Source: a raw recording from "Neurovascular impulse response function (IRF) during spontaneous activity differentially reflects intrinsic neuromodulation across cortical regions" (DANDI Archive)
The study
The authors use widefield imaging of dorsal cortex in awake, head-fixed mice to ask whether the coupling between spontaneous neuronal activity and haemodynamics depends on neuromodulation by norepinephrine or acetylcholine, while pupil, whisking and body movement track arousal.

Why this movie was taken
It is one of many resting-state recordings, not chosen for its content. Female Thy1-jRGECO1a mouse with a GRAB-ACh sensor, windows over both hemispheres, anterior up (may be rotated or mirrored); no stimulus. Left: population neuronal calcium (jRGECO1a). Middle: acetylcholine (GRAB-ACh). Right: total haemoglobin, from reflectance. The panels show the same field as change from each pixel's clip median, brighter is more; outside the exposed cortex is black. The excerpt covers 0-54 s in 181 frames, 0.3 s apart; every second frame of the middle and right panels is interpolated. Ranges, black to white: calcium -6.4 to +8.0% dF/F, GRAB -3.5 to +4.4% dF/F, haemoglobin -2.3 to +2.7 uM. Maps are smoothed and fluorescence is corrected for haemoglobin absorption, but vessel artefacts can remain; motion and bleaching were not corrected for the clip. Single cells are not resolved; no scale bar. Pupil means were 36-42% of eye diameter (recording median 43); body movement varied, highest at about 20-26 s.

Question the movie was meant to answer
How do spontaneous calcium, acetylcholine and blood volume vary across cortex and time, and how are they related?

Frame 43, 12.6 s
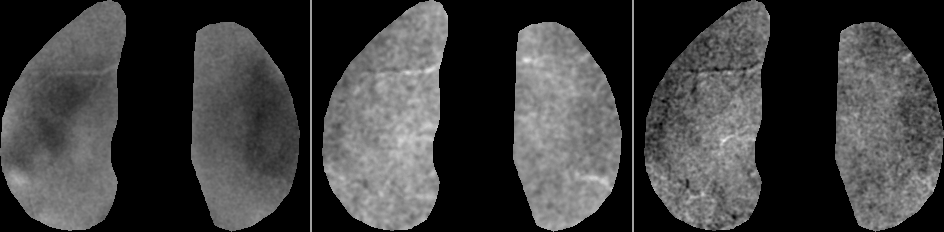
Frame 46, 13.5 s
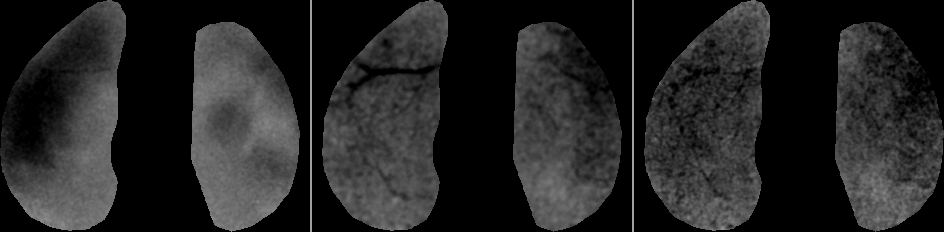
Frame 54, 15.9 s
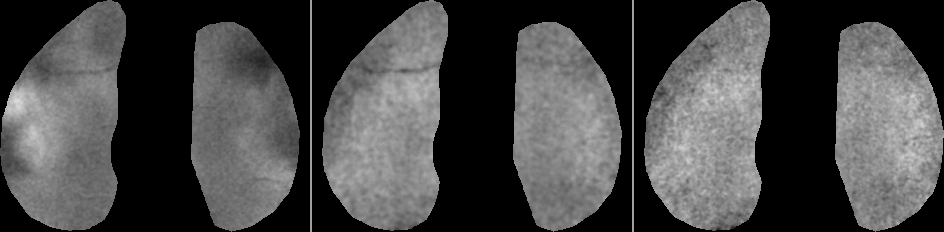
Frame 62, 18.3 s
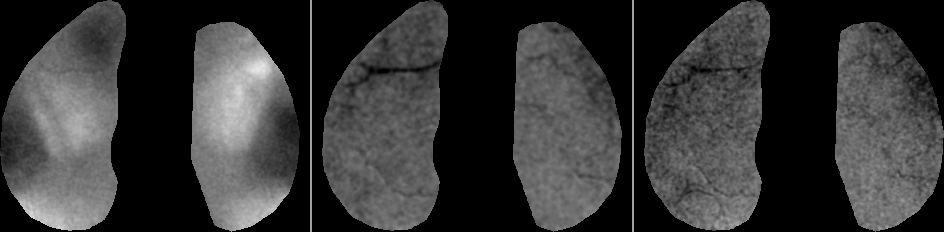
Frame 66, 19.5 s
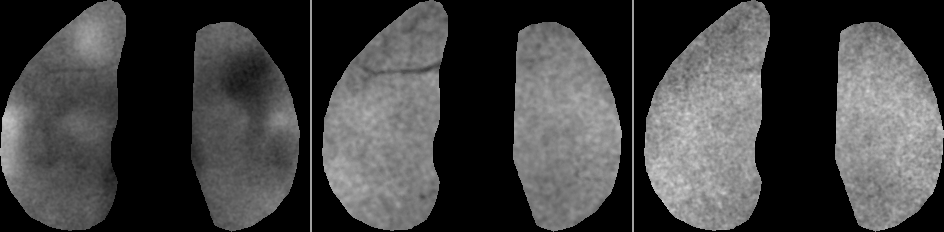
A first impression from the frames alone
Local blood-volume responses appear after bursts fired at low GRAB-ACh and are missing after bursts fired at high GRAB-ACh. Seen across the notes and frames: bursts fired while GRAB-ACh was low or falling were followed by a rise in haemoglobin over the active cortex (21.3-21.9 s then 22.8 s; 31.2 s then 31.8-32.4 s; 38.4-39.0 s then 39.6 s; 46.8 s then 47.4-48.0 s). Bursts fired while GRAB-ACh was raised gained no clear local response (12.0, 16.8, 33.0-33.6 s). Inference: acetylcholine, or the arousal state it marks, may alter the gain from pyramidal firing to arteriole dilation. This may account for failures that the notes put down to burst length, and it bears directly on the study question. Counter-evidence: the anterolateral plateau held at 10.8-11.4 s while GRAB-ACh was high. Confound: a high GRAB-ACh level tends to come just before a cortex-wide haemoglobin fall that could hide a local rise. The sample is a handful of events.

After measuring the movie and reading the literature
Cortex-wide blood swings mimic acetylcholine-gated blood responses
In one mouse, bursts of brain activity looked as if they drew local blood only when the acetylcholine signal was low, but once the blood change shared by the whole cortex is removed, bursts of equal strength gain about as much local blood at high signal as at low.

When cortical neurons fire together, nearby arterioles dilate about a second later. The first reader thought this happened only when the acetylcholine sensor was dim, and proposed that acetylcholine, or arousal, turns the coupling down. Two tests that would settle the chemistry, a mutant sensor and receptor blockade, are not among these files; what can be tested is the gain.

The visible contrast is there in all seven named bursts: after the four at low GRAB, haemoglobin in the active cortex rose 0.46-1.64 uM at 1.2 s; after the three at high GRAB it fell 1.49-2.21 uM. But the rest of the cortex fell nearly as much or more at the high-GRAB bursts. One shared trace carries 80% of the haemoglobin variance and correlates with GRAB at 0.75. High GRAB usually means blood volume near a crest, about to fall. Cortex with no local activity shows the same: +0.54 uM after low GRAB, -0.69 after high, with the same ordering in 6 of 6 movies.

The chosen bursts also differ in strength: 0.8-1.6% local calcium contrast at high GRAB, 2.1-3.8% at low. With the shared signal removed, gain is 0.98 at low and 1.00 at high GRAB (p 0.51). Strong activity at high GRAB raised local blood in 10 of 12 time points, by 0.26 uM, against 0.21 uM and 21 of 25 at low GRAB; weak activity raised almost none in either state. A gain change of 0.2 per SD, injected before the shared signal was removed, was recovered as 0.19. Over five acetylcholine movies (four mice) the pooled interaction is +0.041 +- 0.041; one of five is negative (-0.29, p 0.09), and single mice other than this one are too noisy to exclude a moderate effect.

GRAB is also a doubtful clock for acetylcholine here. Its panel carries the vessel pattern of the haemoglobin panel (fine-scale r 0.81, -0.01 when shifted in time). Imperfect absorption correction, with some motion, is the likely cause, which is inferred.

Some facts do not fit. The 16.8 s burst fell 0.32 uM short of prediction, second lowest of 80 time points, and also the weakest; 12.0 s fell 0.17 short. GRAB foretells the cortex-wide fall beyond the blood level (partial r -0.67; -0.31 in the same mouse's other clip; weak elsewhere), which would be an added vascular signal, not a gain.

The mechanism is known: a local response summed with a falling ongoing fluctuation looks small (PMC3488699), and awake cortex has separable local and global haemodynamics (PMC4922613). The record's abstract reports arousal-dependent failure of the impulse response with norepinephrine; its full paper was not found. The observation is a fair reading of the raw pictures; cholinergic gain is not supported.

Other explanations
1. Acetylcholine, or the arousal it marks, lowers local neurovascular gain (first reader). For: raw contrast in 7 of 7 named bursts; shortfalls at 12.0 and 16.8 s; rec_16137754 (gain 1.43 low, 0.71 high, p 0.09; -0.39, p 0.04 at 1.8 s state lag, but +0.04 with a median reference). Against: main clip 0.98 v 1.00, 95% about -0.07 to +0.13; 1 of 5 ACh movies negative; pooled +0.041+-0.041. Other mice singly have wide ranges (for example -0.66 to +0.07), so a moderate effect in one mouse is not excluded. Likelihood 0.05.

2. An acetylcholine or arousal signal drives or foretells a cortex-wide HbT fall (additive, not gain). For: partial r given HbT now -0.67 here, -0.31 in the same mouse's other clip. Against: -0.08, -0.11, -0.19 in the other three ACh mice, -0.09 with GRAB-NE; HbT leading GRAB by 0.6 s correlates 0.72; contamination. Likelihood 0.07.

3. Dilation ceiling when HbT is already high. For: high-GRAB bursts sat at above-mean HbT. Against: HbT-level by gain interaction +0.08, p 0.12, the wrong sign. Likelihood 0.03.

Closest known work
Nearest: PMC3488699 (opened): evoked HbT responses in anaesthetised rodent barrel cortex look smaller when the ongoing fluctuation is descending, by linear superposition; subtracting phase-matched null trials makes them similar. Same: mechanism, and equality after removing the ongoing signal. Differs: stimulus-evoked, anaesthetised, no acetylcholine sensor. Left as new: only a demonstration with spontaneous bursts and a GRAB trace, a caution rather than a finding.
- PMC4922613 (opened): haemodynamics in awake mouse visual cortex split into a local part and a global part correlated with pupil. Differs: visual stimulation, no calcium or ACh.
- PMC10352318 (opened): in neonates, arousal transitions occlude evoked blood-volume rises. Differs: sleep-wake, neonates.
- PMC10592480 (opened): in awake widefield imaging neural events are followed by HbT rises in almost all regions, consistent with linear convolution. Differs: no ACh sensor.
- PMC9010417 (opened): locomotion and its timing alter evoked haemodynamics. Differs: locomotion, not ACh.
- PMC11177117 (opened): jRGECO1a, GRAB-ACh3.0 and haemoglobin method; describes haemodynamic modulation of fluorescence and its correction. The passages read do not test gain by ACh.
- PMC12119086 (search hit only, not opened): haemodynamic occlusion artefacts in fluorescence imaging.

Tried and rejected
- Gain by global calcium: nominal p 0.03 and 0.01 in two other mice, 0.64 in the main clip; not pursued.
- Main clip with GRAB smoothed over 3 s: +0.10, p 0.03, opposite to the claim; other variants (lags, HbT-regressed GRAB, median reference) -0.04 to +0.07.
- rec_16137786: positive interaction at 0.6 s lag and with smoothed GRAB (+0.27 and +0.18, both p 0.05), opposite to the claim. All uncorrected for many tests.
- GRAB-NE events: residual v HbT-regressed GRAB rho -0.57, p 0.02, in the claimed direction, but FIR interaction -0.12, p 0.20.
- Processing as cause: per-pixel median subtraction and linear display scaling cannot make a GRAB-dependent gain; saturation is about 0.1-0.2% of pixel values per limit; no repeated frames. Haemoglobin correction could create the GRAB-HbT link. The 54 s excerpt and picking 7 bursts by eye produced the apparent failure. My own global removal was tested by injection.
- Correction to the first draft: 16.8 s is the second, not the largest, shortfall.
- Limits: 0.6 s HbT sampling, motion not corrected, neighbouring points not independent, so SEs are optimistic.

